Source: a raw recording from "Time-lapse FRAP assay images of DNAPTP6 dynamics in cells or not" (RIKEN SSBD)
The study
DNAPTP6 (SPATS2L) is an RNA-binding stress-granule protein that binds RNA G-quadruplexes (rG4). The cell-free set comprises three FRAP recordings (protein alone, with the rG4 oligomer TERRA, or with the non-rG4 control mTERRA) and one time-lapse without bleaching, in PEG. The mouse strain and cell line in the archive belong to other experiments; there are no cells here.

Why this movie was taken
It is the protein-alone FRAP recording. The acquisition name indicates 30 µM protein (noted as SUMO-DNAPTP6), 40 mM Na and no Mg. Grey is fluorescein-labelled DNAPTP6 in one confocal plane; the field is 11.9 µm wide (0.0194 µm per pixel). There are 60 frames over 0 to 294.4 s. Frames 1-5 (0-20 s, every 5 s) are pre-bleach; frames 6-8 are at 24.9, 29.8 and 34.4 s; later frames are 5 s apart. Two 0.26 s bleach pulses were given, inferred to fall just before frames 6 and 7, on one 0.48 µm spot 37% from the left and 35% from the top. Frames were binned, smoothed and shown at fixed contrast, without correction for drift, focus or fading. Bleach settings differ between the FRAP recordings. Temperature and time since mixing are unknown.

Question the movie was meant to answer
How does fluorescence in the bleached spot and the rest of the condensate change over time after bleaching, when no RNA is added?

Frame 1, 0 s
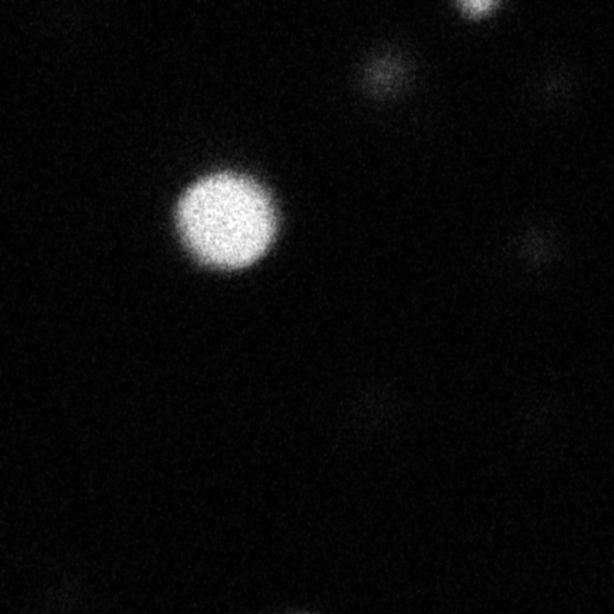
DNAPTP6 has separated from solution into protein-rich condensates, with PEG as a crowder and no RNA added, so protein-protein contacts alone must hold them together. In cells this RNA-binding protein joins stress granules, where RNAs, including rG4-forming ones, could add further links; here that contribution is removed, which makes this the baseline for the TERRA and mTERRA recordings. The SUMO noted in the sample name is probably a solubility tag, and it may itself weaken or alter these contacts.

Fluorescein-labelled protein is concentrated in a nearly circular body about 2 µm across, with very little signal in the surrounding dilute phase. The rounded outline suggests that surface tension shaped the condensate while it could still flow, but a body that has since gelled could keep the same shape. The interior is uniform apart from fine grain that is probably detector noise, so no core or shell is resolved. The fainter bodies nearby are probably condensates lying above or below the confocal plane.

The bleach will strike near the centre of this condensate, on a spot about a quarter of its diameter. If molecules exchange partners readily, unbleached neighbours should diffuse in while the rest of the condensate dims; if contacts are long-lived, the hole should persist. Nothing has been bleached yet.

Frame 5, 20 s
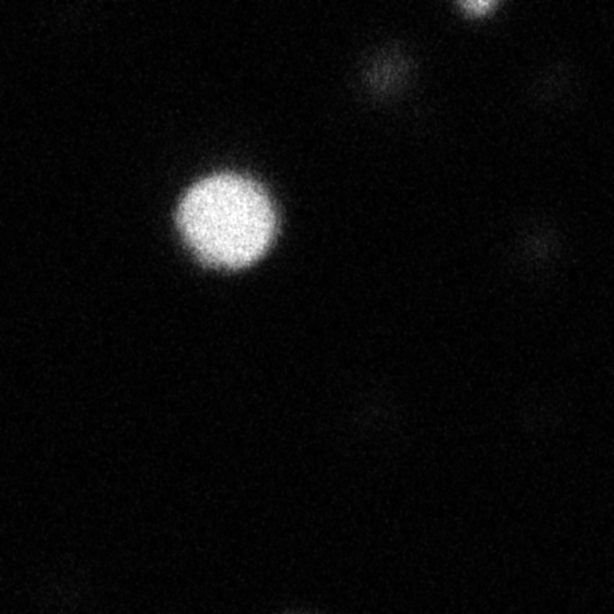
The DNAPTP6 condensate holds steady through the pre-bleach period: its diameter, outline and fluorescence show no clear change over 20 s, so there is no visible growth, dissolution or fading from imaging. The fine interior grain differs from frame to frame, which supports reading it as noise rather than fixed protein clusters.

This stability says nothing yet about molecular mobility, because labelled molecules trading places inside a uniform condensate, or with the dilute phase, would leave the picture unchanged. A fluid at steady state and a gel would look alike here.

The condensate also barely moves. A free 2 µm body in water would typically wander by micrometres in 20 s, and PEG would slow but probably not stop this, so it has probably settled on the glass. The faint neighbours stay put too; they may be smaller condensates on the same surface, below the focal plane. With no contact between condensates, fusion cannot report on fluidity here.

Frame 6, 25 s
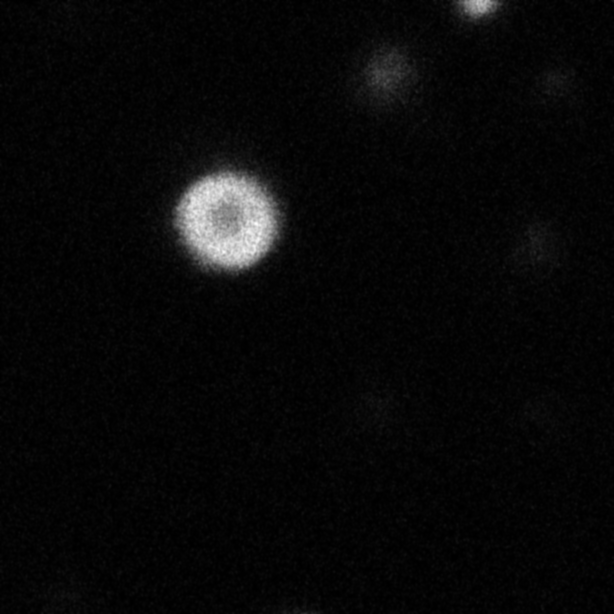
The first bleach pulse has destroyed fluorescein on part of the DNAPTP6 at the condensate's centre, leaving a dim patch about 0.6 µm across. The protein itself is presumably still there: the outline and diameter are unchanged, so the pulse did not visibly dissolve or deform the condensate.

The patch is still local, so DNAPTP6 did not mix across the condensate during the 0.26 s pulse and the short wait before imaging. A freely diffusing protein would cross this distance in milliseconds and spread the loss everywhere, so crowding and protein-protein contacts must slow it greatly. That does not yet separate a viscous liquid from a gel.

The patch keeps more than half the surrounding signal, through incomplete bleaching, out-of-focus light or early refilling. Its soft edge and the slightly dimmer surroundings could reflect some exchange, but stray bleaching light would do the same. A second pulse is expected before the next frame, so recovery cannot be judged yet.

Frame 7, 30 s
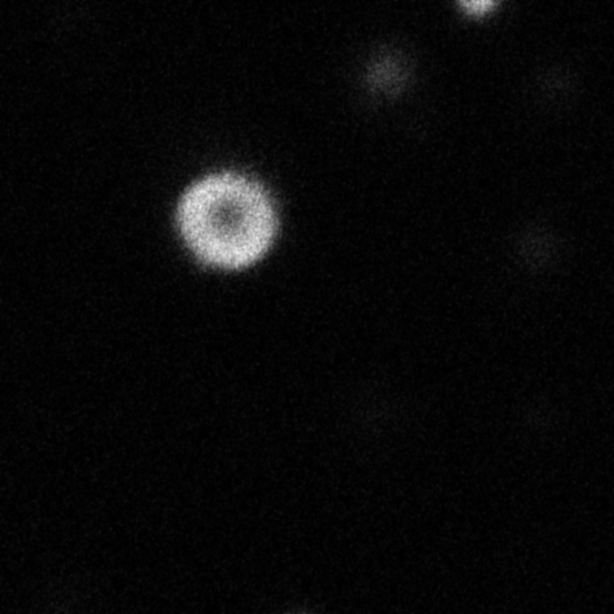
The second bleach pulse has removed more fluorescein from the DNAPTP6 at the condensate's centre, so the patch is now darker, at roughly half the surrounding signal, and has a wider, more graded edge. The outline and diameter hold, so the protein body again shows no sign of dissolving or deforming.

The patch is also deeper relative to its surroundings. If the two pulses were equally strong, molecules had probably not fully refilled the first hole in the roughly 5 s between them, since a fully mixed condensate would have given a second hole of similar relative depth.

The surrounding ring has dimmed somewhat, while the neighbouring condensates have not clearly faded, which points to a local loss. Bleached molecules spreading outward from the first hole would widen the patch and dim the ring, but so would stray light from the second pulse. Frames from here on, with no further pulse expected, can separate these.

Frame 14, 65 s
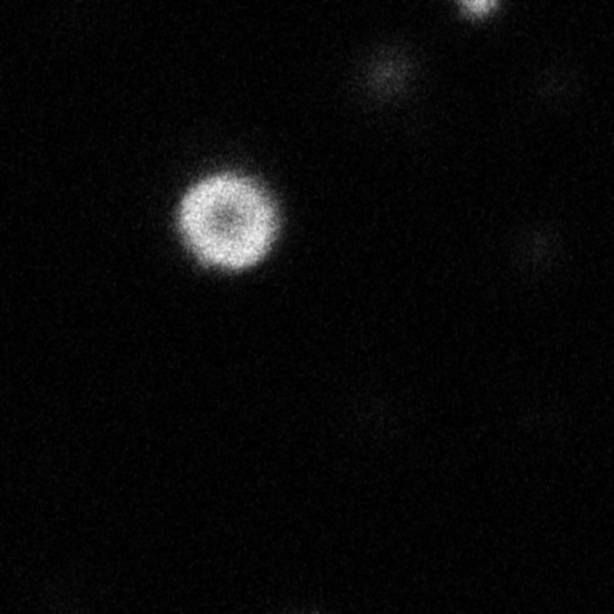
DNAPTP6 is refilling the bleached centre only slowly. About 35 s after the second pulse the patch is still plainly visible, though shallower, with its core raised from roughly half to about 60% of the surrounding signal. With no further pulse expected, this favours unbleached protein moving in from the ring while bleached protein moves out, though some fluorescein recovering from a reversible dark state could add to it.

If in-plane mixing alone were responsible, incomplete recovery over this time would suggest an effective diffusion coefficient of roughly 0.001 µm²/s or less. Long-lived protein-protein contacts could set that pace, in a very viscous liquid or a partly gelled network.

The ring has also brightened, from about 84% to 90% of its pre-bleach level, mostly within 20 s of the second pulse. Swapping molecules between centre and ring should have dimmed the ring slightly, so the imaged section has gained signal overall. Resupply from the dilute phase and fluorescein leaving a dark state are both possible, and the movie does not separate them. The size and outline stay essentially constant, so the recovery happens within a stable body.

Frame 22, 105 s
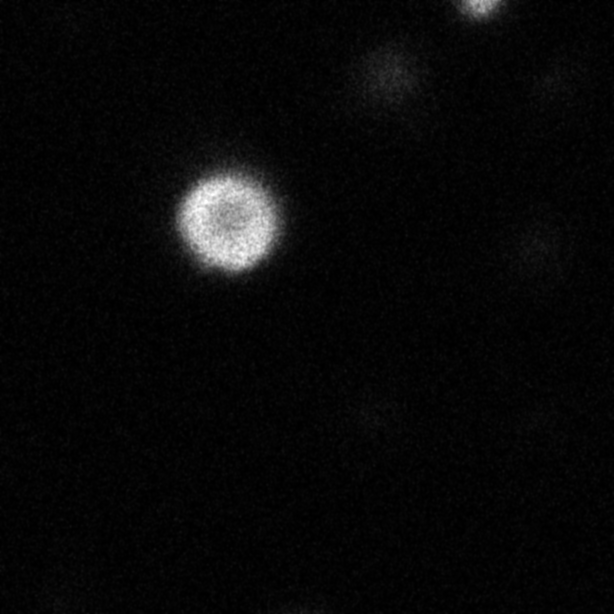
The bleached centre of the DNAPTP6 condensate keeps refilling, which suggests that at least part of the protein is still changing partners. About 75 s after the second pulse the core has risen to nearly 70% of the ring's signal, and the patch has become a shallower dip. The change is gradual, with no sudden step.

Over these 40 s the centre gains about three times as much as the ring, so the contrast is evening out, as slow mixing within the dense phase would do. The dip does not clearly widen, staying about 0.7 µm across at half depth, although in a condensate this small widening would be hard to see. Exchange with molecules arriving throughout the body, or fluorescein still leaving a dark state, could contribute. The neighbouring condensates are dimmer and more diffuse and one edge of this one is softer, so a slow focus drift has begun and may soften the hole a little.

The ring brightens slightly, to about 93% of its pre-bleach level, rather than dimming as internal exchange alone predicts, so the section is still gaining a little signal. The remaining dip could be slow protein still arriving or an immobile fraction; the curve has not levelled off enough to tell.

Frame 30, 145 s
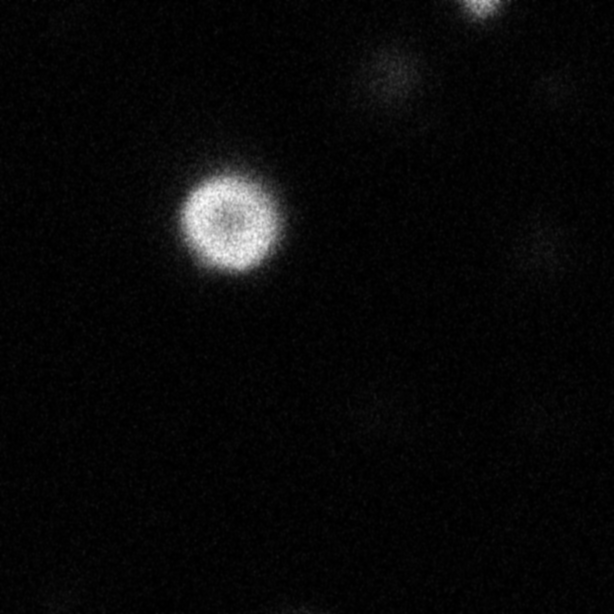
DNAPTP6 exchange into the bleached centre has slowed but not stopped. About 115 s after the second pulse, the core sits at a little over 70% of the ring's signal. The gain over these 40 s is only about 3 to 4%, roughly half that of the previous 40 s, and it shows as a steady trend across frames rather than between any two of them.

Slowing like this does not require a trapped fraction. As the hole becomes shallower, the concentration difference driving net exchange of bleached for unbleached molecules shrinks, so a single slow population would also show a long tail. The loss of contrast so far would suit an effective diffusion coefficient of about 0.0003 µm²/s, toward the lower side of the earlier bound, if in-plane mixing were its only cause. A mixture of faster molecules and ones held in long-lived protein contacts would look similar at this stage.

The ring is nearly steady, at about 94% of its pre-bleach level, and the condensate's size shows no clear change. The condensate and its neighbours shift slightly together, which indicates stage drift rather than movement of the condensate.

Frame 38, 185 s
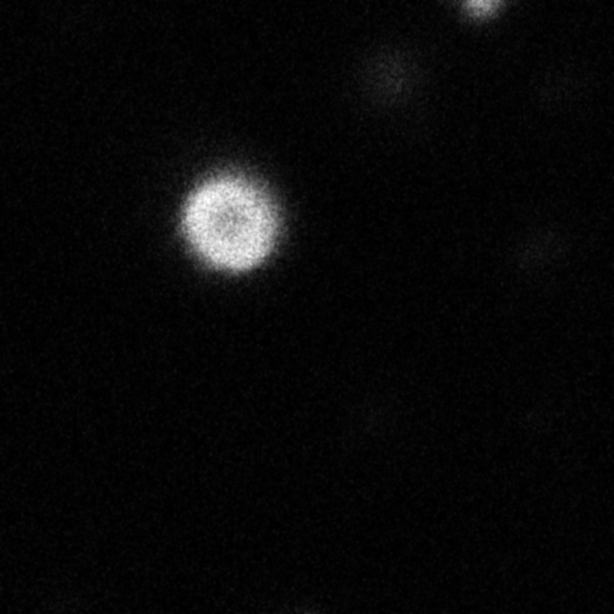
DNAPTP6 is still not fully mixed about 155 s after the second pulse: the bleached centre remains as a shallow dip, now at about 76% of the ring's signal. It has gained about 5% over these 40 s while the ring stayed level, so recovery continues without a plateau. That fits continued slow exchange of partners, though it cannot rule out a smaller share of protein held in place.

The condensate's edge has become more diffuse, mainly on one side, while its diameter has not clearly changed. Protein leaving into solution could soften an edge, but a dissolving body should also shrink, so focus drift is more likely; the neighbouring condensates also dim and spread. That matters for the reading, because defocus would make the hole look shallower without any molecules moving. The late filling is therefore weaker evidence for mobility than the clear rise seen by 105 s.

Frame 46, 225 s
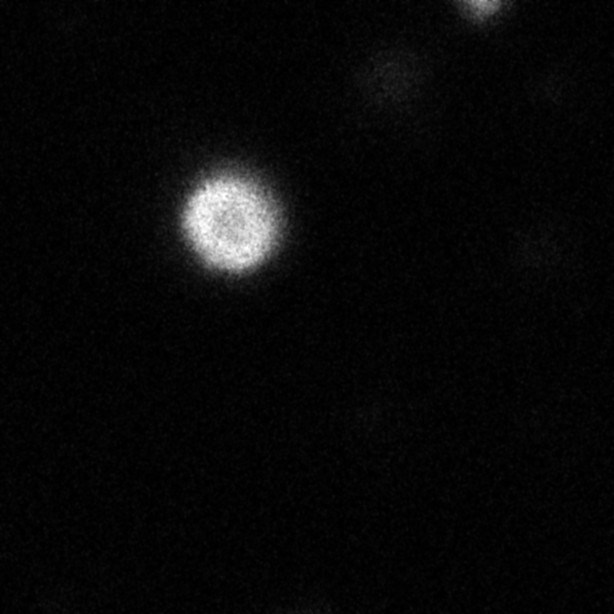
DNAPTP6's bleached centre keeps recovering over these 40 s. About 195 s after the second pulse it stands at roughly 83% of the ring's signal, up about 7%, while the ring holds near 94 to 95% of its pre-bleach level. A tail from a single slow process should be flattening by now, so this slightly faster rise is probably partly an effect of the focus drift.

The lasting dip still does not require immobile protein. With an effective diffusion coefficient of a few ten-thousandths of a µm²/s, a molecule would travel only about half a micrometre in this time, less than the condensate's roughly 1 µm radius. Evening out the whole body would probably take several minutes, so even a single slow, mobile population should leave a dip now. A fraction held in long-lived protein contacts would look much the same.

The condensate keeps its size and nearly round outline, with no visible dissolution or growth. Its edge is softer on one side and the neighbours continue to dim, so defocus still limits how far the late filling can be trusted.

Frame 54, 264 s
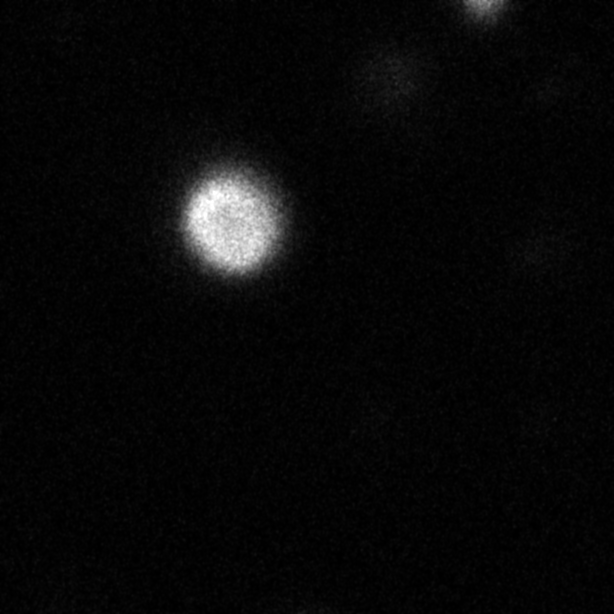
DNAPTP6's bleached centre has gained a little more and is now hard to pick out. About 235 s after the second pulse it is at nearly 88% of the ring's signal, some 4% higher than 40 s ago. Part of that is the ring itself slipping by about 1% as the edge blurs, so the filling of the centre is smaller than the change in contrast.

Taken at face value, about three quarters of the original contrast between centre and ring has now gone. Protein locked in place would keep its share of that contrast, so no more than roughly a quarter could be immobile, and slow diffusion alone could account for the rest. Defocus weakens this bound, since the condensate's edge has softened further on one side.

The ring now looks brighter opposite that blurred side. A lasting difference in protein density across one condensate is unlikely; uneven focus is the probable main cause, and the blurred side had also lost more fluorescein to the slightly off-centre bleach. The condensate shows no clear shrinkage. Its neighbours are still there but dimmer and more spread, the nearest at about half its starting signal, which again points to focus rather than to dissolution.

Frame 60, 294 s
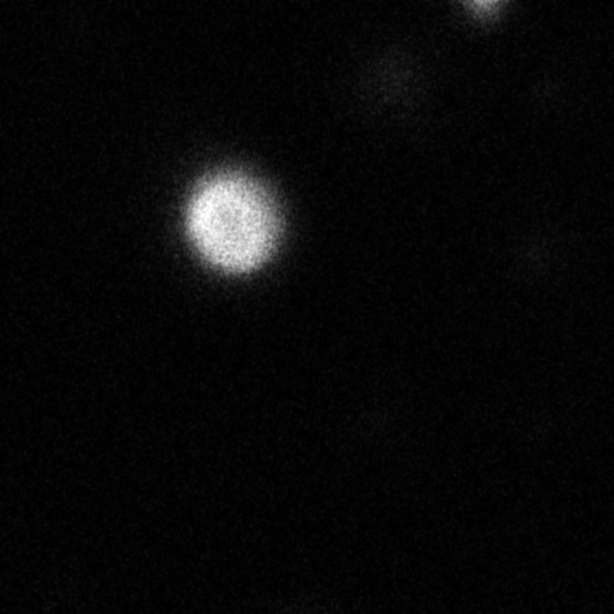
DNAPTP6 shows little further net exchange over these last 30 s. About 265 s after the second pulse a faint central dip remains, at roughly 90% of the ring's signal. The contrast still falls slightly, but more of that comes from the blurring ring, which drops by about 2 to 3%, than from the centre, which gains perhaps 2%.

Over the whole recording, the bleached centre rose from about 44% to 85% of its own pre-bleach level, fastest before 105 s and with a long tail afterwards. DNAPTP6 alone therefore probably forms a slowly exchanging dense phase rather than a fully arrested gel. Slow diffusion through persistent protein-protein contacts could explain most of the lost contrast, but not the net brightening of the ring, which needs resupply or fluorescein recovery. A minor immobile fraction remains possible, because the tail was followed neither to a clear plateau nor to uniformity, and the soft edge on one side still points to defocus.

The ring recovered to about 95% before this late slip, and the condensate keeps its size, so recovery took place within a stable body. Whether TERRA speeds or slows it cannot be judged from this recording.

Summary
DNAPTP6 forms a dense, nearly round condensate about 2 µm across without added RNA, so protein-protein contacts, helped by PEG crowding, are probably enough to hold it together. It stays stable from 0 to 20 s. Two pulses then destroy fluorescein near its centre, leaving a patch at roughly half the ring's signal at 30 s, with no visible change in the condensate's size or outline.

The patch refills slowly and without a step, to about 60% of the ring by 65 s, 68% by 105 s, 71% by 145 s, 76% by 185 s, 83% by 225 s and 90% by 294 s. The ring brightens too, so the whole section climbs from about 79% to 90% of its pre-bleach signal by 145 s, most of it by 65 s. Exchange inside a closed body would not add signal, so resupply from the dilute phase or fluorescein leaving a dark state probably contributes. If in-plane mixing alone evened out the contrast, the effective diffusion coefficient would be about 0.0003 µm²/s, slow enough to imply long-lived contacts. The condensate neither clearly shrinks nor grows. Focus drift makes the late frames less certain.

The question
The movie answers this partly. Without RNA, the bleached spot drops at 25 and 30 s to about 44% of its own pre-bleach level, recovers fastest before 105 s, then keeps rising to about 85% of that level at 294 s. The ring dims to about 84% by 30 s, regains about 95% by 145 to 225 s, then slips to about 91% as the edge blurs. DNAPTP6 is therefore probably slowly mobile rather than fully arrested.

The immobile fraction remains unresolved, because recovery reaches neither uniformity nor a clear plateau. Neighbours dim and one edge softens from roughly 70 s onward, which shows defocus that can hide the hole, and the condensate drifts sideways by roughly 0.1 µm, so a small fixed measuring spot would slightly misreport recovery. The effect of TERRA requires the other recordings.

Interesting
1. The ring brightens while the centre fills, mostly within about 20 s of the second pulse. The gain is clear; its cause is not. Unbleached protein could be arriving from the dilute phase, or fluorescein could be leaving a dark state; focus drift could add a little. Bleaching whole condensates in focus-locked z-stacks, with a photostable dye, would test this.

2. The condensate is round, yet its protein mixes slowly. It may have rounded while more fluid and then stiffened, or a viscous liquid may simply have had enough time to relax. Slow mixing is fairly likely; ageing is a guess. FRAP and forced fusion at set times after mixing would test it, with and without the SUMO tag.

3. The hole grows shallower without clearly widening, staying about 0.7 µm across at half depth to 185 s. Internal diffusion should widen it, but the small condensate and the defocus make that hard to see, so confidence is low. In one model of condensate exchange, molecules pass through pores and attach throughout the interior (PMC13645380), which could also fill a hole in place. Varying spot size and comparing half-bleached with fully bleached condensates, as in PMC9758202, would separate internal mixing from exchange with the solution.

